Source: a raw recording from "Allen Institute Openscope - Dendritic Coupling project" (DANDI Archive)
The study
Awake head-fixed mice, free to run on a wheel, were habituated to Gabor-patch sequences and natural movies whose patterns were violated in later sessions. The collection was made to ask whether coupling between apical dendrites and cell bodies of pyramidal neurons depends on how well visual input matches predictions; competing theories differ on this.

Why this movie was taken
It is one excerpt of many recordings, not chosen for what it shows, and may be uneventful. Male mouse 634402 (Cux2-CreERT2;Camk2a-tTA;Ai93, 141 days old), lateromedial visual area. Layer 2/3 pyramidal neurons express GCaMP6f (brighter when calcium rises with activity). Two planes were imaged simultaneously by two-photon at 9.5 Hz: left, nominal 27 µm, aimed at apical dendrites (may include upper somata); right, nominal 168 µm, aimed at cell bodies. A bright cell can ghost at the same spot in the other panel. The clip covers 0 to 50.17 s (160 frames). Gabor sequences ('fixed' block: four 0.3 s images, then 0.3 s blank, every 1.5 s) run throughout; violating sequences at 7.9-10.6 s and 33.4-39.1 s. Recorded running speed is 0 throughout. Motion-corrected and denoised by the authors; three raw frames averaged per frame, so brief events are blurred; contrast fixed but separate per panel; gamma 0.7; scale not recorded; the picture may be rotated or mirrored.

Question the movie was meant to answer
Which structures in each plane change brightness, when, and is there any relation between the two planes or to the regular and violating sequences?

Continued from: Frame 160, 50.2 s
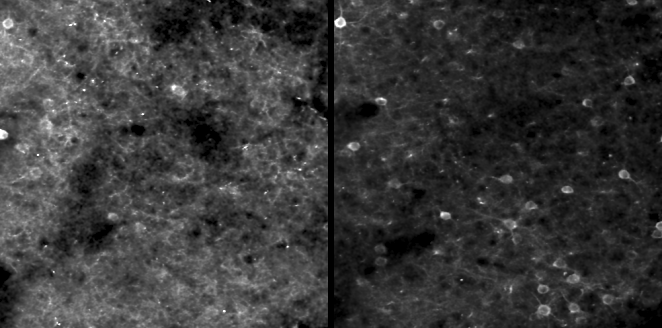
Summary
Layer 2/3 pyramidal neurons turn spikes into somatic calcium rises, reported by GCaMP6f, while their apical dendrites can admit calcium through backpropagating spikes or local synaptic events. Over 50 s, in a stationary mouse, deep neurons fired sparsely and mostly in turn. One was saturated at 0 s, burst again at 1.6 s and then recovered; others fired near 3.5, 8.2, 11.4, 15.1, 24.0, 30.9, 35.3, 43.5 and 49.5 s. Most cleared their excess calcium within about 1 s, as expected once a short burst ends. Strong bursts sometimes revealed dendrites, as at 8.5, 9.8 and 13.9 s, probably because spikes invaded them. Groups of superficial processes had bouts at 7.6, 17.7 and 20.5 s, at 26.8 s, and at 35.0, 39.4 and 50.2 s. An upper soma at the left edge repeatedly brightened for seconds and was bright again at the end. Most neurons stayed near baseline throughout.

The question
The movie answers this partly. Single deep somata with some proximal dendrites, a few upper somata, and superficial processes and puncta changed brightness. Many matched changes between planes, such as the soma at 0 s, are probably ghosts, at roughly a seventh of the deep signal. Two relations are not ghosts, because the superficial processes lie away from the matching spot. A compact deep body at the lower edge rose with a beaded strand, a lower-edge segment and other segments in all three bouts at 7.6, 17.7 and 20.5 s (correlations 0.88-0.94, against at most 0.72 anywhere after time-shifting). A diffuse deep body at the right edge rose with three right-side processes, weakly at 10.1-10.4 s and strongly at 26.8 s. These look like one cell seen at two depths, but no connection was traced. Other superficial groups had no consistent deep partner, so uncoupling is neither shown nor excluded. No common response followed the 1.5 s cycle. Violations took 17% of the time and held 9 of 75 deep and 9 of 61 superficial onsets, so there was no excess. Two violating periods are too few to exclude weak or single-cell responses.

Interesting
The lower-edge group may be a tuft active with its own trunk or soma, while the nearest lower-cluster soma fired at other times. High soma-tuft coupling has been reported in layer 5 (PMC6974354), but some layer 2/3 branches fail to load calcium during backpropagation (PMC8979587). I am fairly confident the signals are real and linked, less so that they are one cell. Sparse labelling with reconstruction would test it.

The left-edge upper soma stayed bright for seconds, unlike most deep cells. It fell at similar speed after each bout, and its stepwise rises favour repeated spiking, though slower clearance is not excluded. My confidence is moderate, as it is one cell. Cell-attached recording during imaging would separate these.

A scattered set of centre-right segments fired together at 35.0, 39.4 and 50.2 s, in and out of violations, without a clear parent. It could be one tuft whose soma lies outside the deep plane, or several neurites sharing input. My confidence is low to moderate; a volume scan of the same cells would tell.

